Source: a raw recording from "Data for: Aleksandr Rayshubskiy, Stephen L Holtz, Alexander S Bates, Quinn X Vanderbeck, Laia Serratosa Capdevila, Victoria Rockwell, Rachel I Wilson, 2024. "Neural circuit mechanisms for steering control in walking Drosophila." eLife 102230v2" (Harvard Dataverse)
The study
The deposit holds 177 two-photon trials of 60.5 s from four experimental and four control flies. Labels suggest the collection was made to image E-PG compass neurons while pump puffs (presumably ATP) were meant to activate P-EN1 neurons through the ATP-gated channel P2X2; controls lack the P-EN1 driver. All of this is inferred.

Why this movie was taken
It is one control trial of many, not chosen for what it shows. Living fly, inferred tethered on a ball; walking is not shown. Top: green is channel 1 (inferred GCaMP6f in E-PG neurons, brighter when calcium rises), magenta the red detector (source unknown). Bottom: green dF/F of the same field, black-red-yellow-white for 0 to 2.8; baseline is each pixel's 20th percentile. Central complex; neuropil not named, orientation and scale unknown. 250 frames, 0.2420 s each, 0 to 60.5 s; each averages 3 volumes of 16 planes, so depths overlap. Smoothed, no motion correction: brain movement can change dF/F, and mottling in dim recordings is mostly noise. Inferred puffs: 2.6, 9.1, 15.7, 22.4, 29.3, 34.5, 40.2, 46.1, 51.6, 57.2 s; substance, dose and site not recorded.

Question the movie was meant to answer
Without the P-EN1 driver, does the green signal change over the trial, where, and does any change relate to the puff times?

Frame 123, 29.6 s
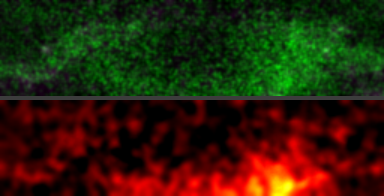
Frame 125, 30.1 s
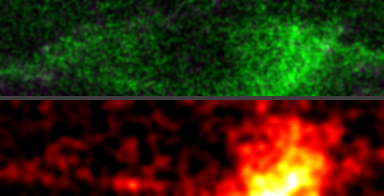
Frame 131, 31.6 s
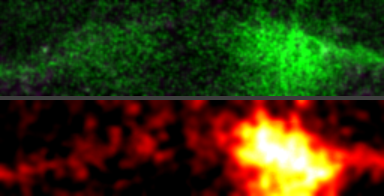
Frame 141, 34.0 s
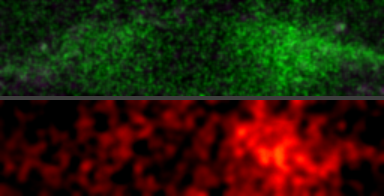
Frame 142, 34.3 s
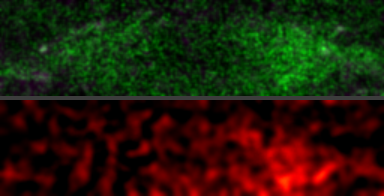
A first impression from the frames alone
One-sided compass activity is accompanied by signal in the outgoing tracts of both sides. At 31.1, 31.6 and most clearly 32.8 s, a thin continuous line of raised dF/F follows the tract on the quiet side, although that limb stays near baseline. The tract next to the active limb is brighter. At 32.8 s the line is also distinct in raw GCaMP6f and runs along the upper margin of the quiet limb toward the midline. From other work, neighbouring E-PG cells in an ellipsoid body sector project to opposite sides of the bridge, so one bump should load axons on both sides. If the line is axonal calcium, it supports the ellipsoid body reading and shows the bump's bilateral output in one field. A weaker signal already lies on the quiet-side tract at 30.1 s, so part of what the notes called leftover lower-edge activity may be tract signal.

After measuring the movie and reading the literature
Compass activity sometimes lights the opposite tract
During one strong burst of activity on one side of a fly's compass ring, and in 16 of 17 bursts in a second fly, a thin nerve tract on the quiet side brightened too, as known wiring predicts, but this was not seen in most other bursts examined.

The tests that would settle this, tracing the fibre to the gall or bridge and measuring axial movement in full stacks, cannot be run on plane-averaged movies. What follows is a signal that was seen and a cause that is inferred.

E-PG compass neurons have dendrites in the ellipsoid body ring and send axons to the bridge and gall. The source paper confirms ring imaging with GCaMP6f under 60D05. In the main movie, one strong bout in the right limb at about 29.5-34 s is accompanied by brightening of the tract leaving the quiet left limb. The line lies on a fibre visible in the average, while its flanks and the left limb stay flat. Red along it does not change, motion-matched frames stay below the peak, and it follows the right limb with no lag. Eight of 17 bout frames exceed all 233 other frames. This is one bout: only 2 of 5 right-limb peaks pass threshold, and the weaker bouts have too little power to decide.

Fly02 gives the stronger support, in mirror image: left-limb bumps raise the right tract in 16 of 17 events, against 6 of 68 tests on placebo lines. Averaging planes cannot easily make a thin line that tracks the opposite limb in both directions, but it could hide active sectors or a small axial shift, and the ring is cropped. These remain open.

Much speaks against a general rule. Right-limb bumps in fly02 do not raise the left tract (0 of 11), nor do bumps in fly01 (0 of 14), and fly23 gives 2 of 11; overall 20 of 59 events in 2 of 4 usable flies. Most negatives are weak, because the expected far signal is below threshold, though fly01's pooled mean of 0.003 is below the roughly 0.011 expected. Where both tracts respond, the far one follows at about 0.24-0.35 of the near one.

The best explanation is axonal calcium in E-PG cells that share active sectors but project to opposite sides. The connectome says that the bump reaches both bridge halves and that every E-PG enters a gall, each gall being served by one bridge-side population. Two-sided bridge bumps have already been imaged. The first reader was right about the line and about the kind of cause; the named bridge output is untested, and these lateral lines more probably run to the gall. What is left as new is a fibre-level view of an expected signal. The unequal sides are worth a note, but sampling is sufficient to explain them.

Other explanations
1. Axial or lateral brain shift (about 10%). Against: red line unchanged, 91 motion-matched frames lower; red-image similarity in the bout 0.779 vs 0.794 +/- 0.021 matched, static dot 0.096 vs 0.088 +/- 0.017, and the line is uncorrelated with either outside the bout (0.03, -0.03); fly02 moves little. For: these are only proxies, and a small axial shift cannot be excluded.

2. Scatter or crosstalk from the bright limb (about 3%). Against: flat flanks, dark nearer limb, thin oblique line, placebo lines mostly negative.

3. Active E-PG sectors on the far tract's side but outside the field or slab (about 20%; may combine with the main explanation). For: the ring is cropped, planes are averaged, and in fly02_14 the far-tract correlation map reaches the upper midline.

4. Other fibres or a non-E-PG cell in the line (about 5-8%). Not testable.

5. Puff response. The bout starts about 0.3 s after the 29.3 s puff; no other puff in this trial gave such a bout, and fly02 shows the tract effect with no puff logged. One coincidence cannot decide it, and it would not alter the tract reading.

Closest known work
Nearest: PMC5440168 (Turner-Evans 2017, opened). Same: E-PG calcium shows two bridge bumps, one on each side, from one ring bump; gall E-PG calcium recorded in dissected brains during P-EN activation. Differs: bridge and gall, not lateral tracts beside the ring in a living fly.

PMC9477501 (Hulse 2021, opened). Same: wiring to both bridge halves and galls. Differs: anatomy only.

PMC5529380 (opened): model with equal bilateral bridge bumps; no tract data.

PMC6386519 (opened): E-PG gall projections, anatomy.

PMC5385387 (opened): projection rules, no imaging.

Left as new: only a fibre-level view of the expected two-sided signal, with unequal sides, in 2 flies.

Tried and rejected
- Motion as sole cause: unlikely after red registration, motion matching and axial proxies; not excluded.
- Bleed-through: unlikely (flanks; placebo 6/68 in fly02).
- Drive by weak right-limb bouts in fly04: not demonstrated (t=1.5; 1 of 4 weak peaks).
- Generalisation to all flies: not supported (20 of 59 events). Fly01 and fly23 near tracts do follow the right limb, but the far tracts are dim and expected signals lie below threshold, so these are weak negatives.
- My earlier statement that fly02's one-way failure at matched amplitude is a clear asymmetry: weakened, because the near tract itself responds weakly to right bumps, and the negative values also reflect decay from preceding left bumps (local baseline -0.029 and -0.036; the decay reading is inference).
- Fly19_08 dropped for motion.
- Lower-edge activity at 30.1 s as tract signal: the tract brightens from f123-126, but the patch was not resolved separately.

